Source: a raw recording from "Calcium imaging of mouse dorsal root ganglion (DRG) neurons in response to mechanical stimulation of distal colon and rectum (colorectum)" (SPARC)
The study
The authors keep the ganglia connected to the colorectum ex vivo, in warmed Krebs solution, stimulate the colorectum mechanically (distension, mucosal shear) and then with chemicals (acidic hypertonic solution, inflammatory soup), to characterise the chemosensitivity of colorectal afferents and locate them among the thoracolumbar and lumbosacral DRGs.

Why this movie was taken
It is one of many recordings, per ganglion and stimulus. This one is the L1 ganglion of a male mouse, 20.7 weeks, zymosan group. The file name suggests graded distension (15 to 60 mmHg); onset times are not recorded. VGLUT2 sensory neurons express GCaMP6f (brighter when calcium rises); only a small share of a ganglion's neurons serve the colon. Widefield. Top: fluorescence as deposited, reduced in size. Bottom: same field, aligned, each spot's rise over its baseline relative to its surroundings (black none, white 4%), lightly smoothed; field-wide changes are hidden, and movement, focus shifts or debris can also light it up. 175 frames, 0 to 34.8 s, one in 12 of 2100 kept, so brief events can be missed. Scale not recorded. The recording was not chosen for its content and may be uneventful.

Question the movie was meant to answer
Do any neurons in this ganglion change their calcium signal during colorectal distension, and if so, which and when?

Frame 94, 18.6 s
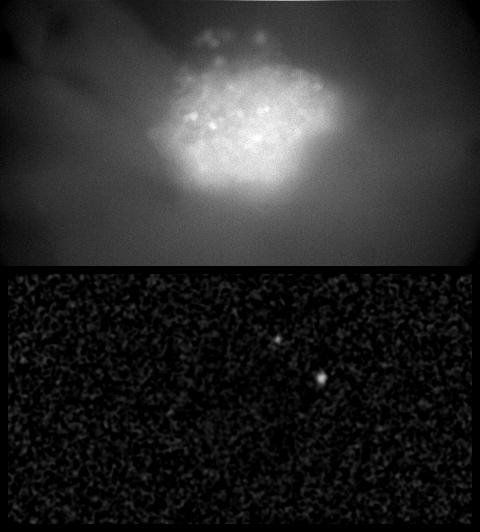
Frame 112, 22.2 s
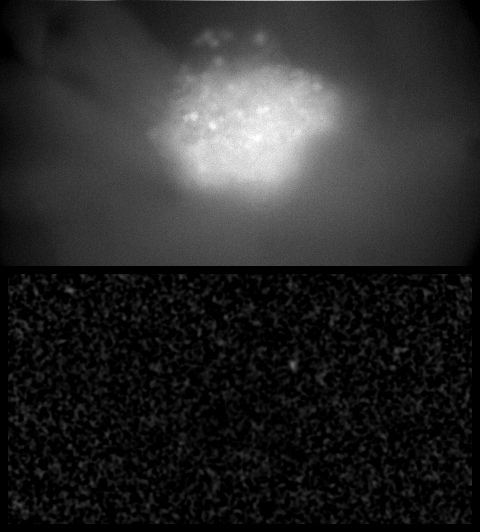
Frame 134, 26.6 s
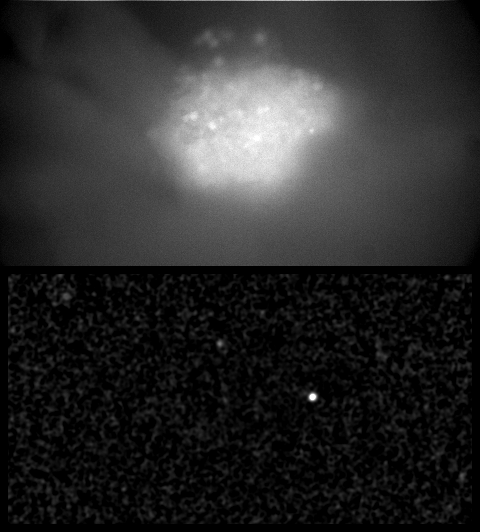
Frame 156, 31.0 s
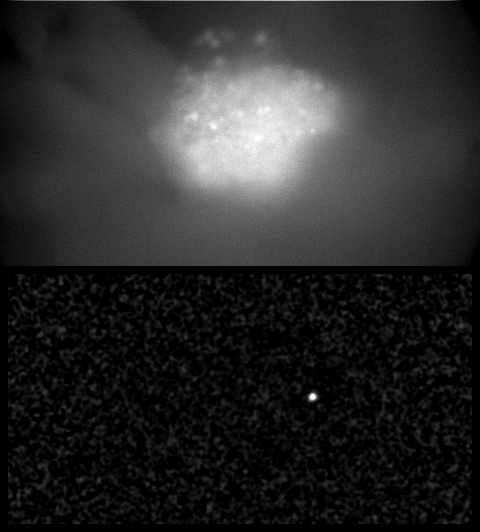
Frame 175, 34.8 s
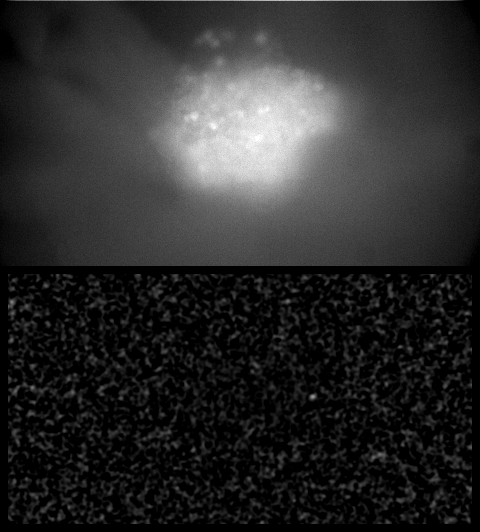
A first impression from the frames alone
Neuron A reloads steeply just after the fourth and largest ganglion shift. Frames: A is absent at 24.8 s, distinct at 25.8 s and clipped by 26.6 s; the notes put its onset 0.3 to 0.6 s after the shift at about 24.9 s, with a raw peak near 13%. It shows no comparable onset after the three smaller shifts. Inference: if the shifts mark graded pressure steps, A could be a high-threshold colonic afferent. Alternatively, traction on the nerve or ganglion could excite A directly, or this could be a spontaneous burst caught by chance. Against a pure distension response: A was loaded before any shift, fired weakly at about 15 s, and kept its load after the fourth spring-back.

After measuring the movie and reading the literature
Neuron lights up once after largest displacement step
One nerve cell in a mouse sensory ganglion brightened about a second after the largest of four tissue shifts that probably mark colon-stretching steps, but it was also active before any step and did not respond in the one repeat of the series, so the timing may well be chance.

What cannot be tested comes first. There is no pressure log, no movement-only control and no second top step at this focus. The one comparable repeat, at another focus, came out negative. The claim is therefore limited to one cell and one event.

That event is real. Neuron A is a compact spot at the edge of an L1 ganglion, visible in raw frames, moving with the tissue and staying bright after the tissue springs back. It was quiet until about 25.2 s, crossed 3 SD for good at 25.6 s, half-rose at 26.0 s and peaked near 27 s, at 10% or 13% depending on the disc. No comparable onset followed the other three shifts. The raw unaligned frames show it, so alignment and smoothing did not create it. Keeping one frame in 12 limits onset precision to 0.2 s and can hide brief events, but cannot produce a rise lasting many seconds.

The shifts are very probably the stimulus clock. Four displacements of roughly 5 s, each larger than the last, match the published 15, 30, 45 and 60 mmHg protocol, and recur in the second distension movie of this ganglion. The pressure values remain inferred.

Whether distension caused the burst is doubtful. A was loaded at 0 s and bumped in mid-step 2. In Lyr1_3s its position rose by 1.9% before the tissue first moved, a value reached by 3 of 500 matched spots. So A can be active without a visible stimulus, and it can be seen at the Lyr1 focus. In Lyr1_2d, at nearly that focus, A responded at 0 of 4 steps. A burst one tenth as large as the main one would have given z about 4.6; one twentieth would have been missed. Because cell B is invisible in both Lyr1 movies, focus still weakens this test.

Evidence the other way is modest. Three of seven onsets timed in the two staircase movies fall within 1.2 s of an upward shift (p = 0.06, post hoc). Long transients in other cells of the shear movies might be stimulus-evoked and are not used as evidence of spontaneity.

The likeliest reading is an ongoing burst coinciding with the top step (about 65%). A high-threshold afferent with after-discharge (about 25%) and direct traction (about 8%) remain open. The nearest opened paper, PMC11017743, already describes spontaneous DRG calcium transients in inflamed mice, and high-threshold colorectal neurons are a standard class. What is left as new is one uncontrolled example. Repeated top steps at this focus with a pressure log, and a movement-only control, would decide it.

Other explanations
1. High-threshold colorectal afferent with after-discharge, recruited only at the step inferred to be 60 mmHg: about 25%. For: four shifts of about 5 s and increasing size match the published 15/30/45/60 mmHg protocol; the only large post-shift onset is at the largest. Against: 1 event; 0 of 1 replicate; activity before stimuli in two movies; decline outlasts the return by over 3 s whereas the group reports recovery in 1-2 s.
2. Direct traction on nerve or ganglion: about 8%. For: displacement largest at step 4. Against: similar displacement in Lyr1_2d gave nothing at A; foot lags the shift by 0.6 s or more. Not separable from rival 1 with these data.
3. Motion, focus, dust or processing artefact: under 2%. Against: signal persists after spring-back, differs at the same resting position before and after step 4, moves with the tissue, and is present in raw unaligned frames. In T13, six locked spots (several outside the ganglion, probably dust) give square steps that return at every spring-back; A does not.

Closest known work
Nearest: PMC11017743 (opened in passages): spontaneous calcium transients in DRG neurons of mice with inflammatory pain, silenced by nerve lidocaine. Same kind of activity as the preferred reading; differs in being in vivo, L4, GCaMP6s, paw and joint inflammation.
PMC7991386 (opened in part): same laboratory, preparation, stimulus, displacement problem and HT-muscular class; differs in pooling classes.
PMC6513768 (opened in part): same method in L5-S1, 18.2% of L6 colorectal afferents HT-muscular, GCaMP6f back to baseline in 1-2 s; differs in ganglion level.
PMC3791392 (not opened, abstract opening only): stretch-activated firing imaged at colonic endings.
LEFT AS NEW: only one uncontrolled example in an L1 ganglion of a zymosan-group mouse; no new principle.

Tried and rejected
Motion artefact: rejected. First registration script failed, redone. T13 as positive control for step-locked neurons: rejected, its locked spots behave like dust and its alignment was jittery; no clean step-locked neuron was available. Injection of A's burst into Lyr1_2d used as the positive control instead; the same census also recovers cell E there (7.0%). Looser null for the Lyr1_3s event (99th percentile 1.75 against A 2.0, 400 spots) replaced by a pre-movement window and brightness-matched spots (3 of 500). L6: irregular displacement, no staircase. Other listed mice not opened (limit of five). Pooled onset test not relied on: p 0.04-0.085 depending on which onsets count. Searches for ongoing zymosan afferent activity and traction-evoked DRG firing found no direct match.

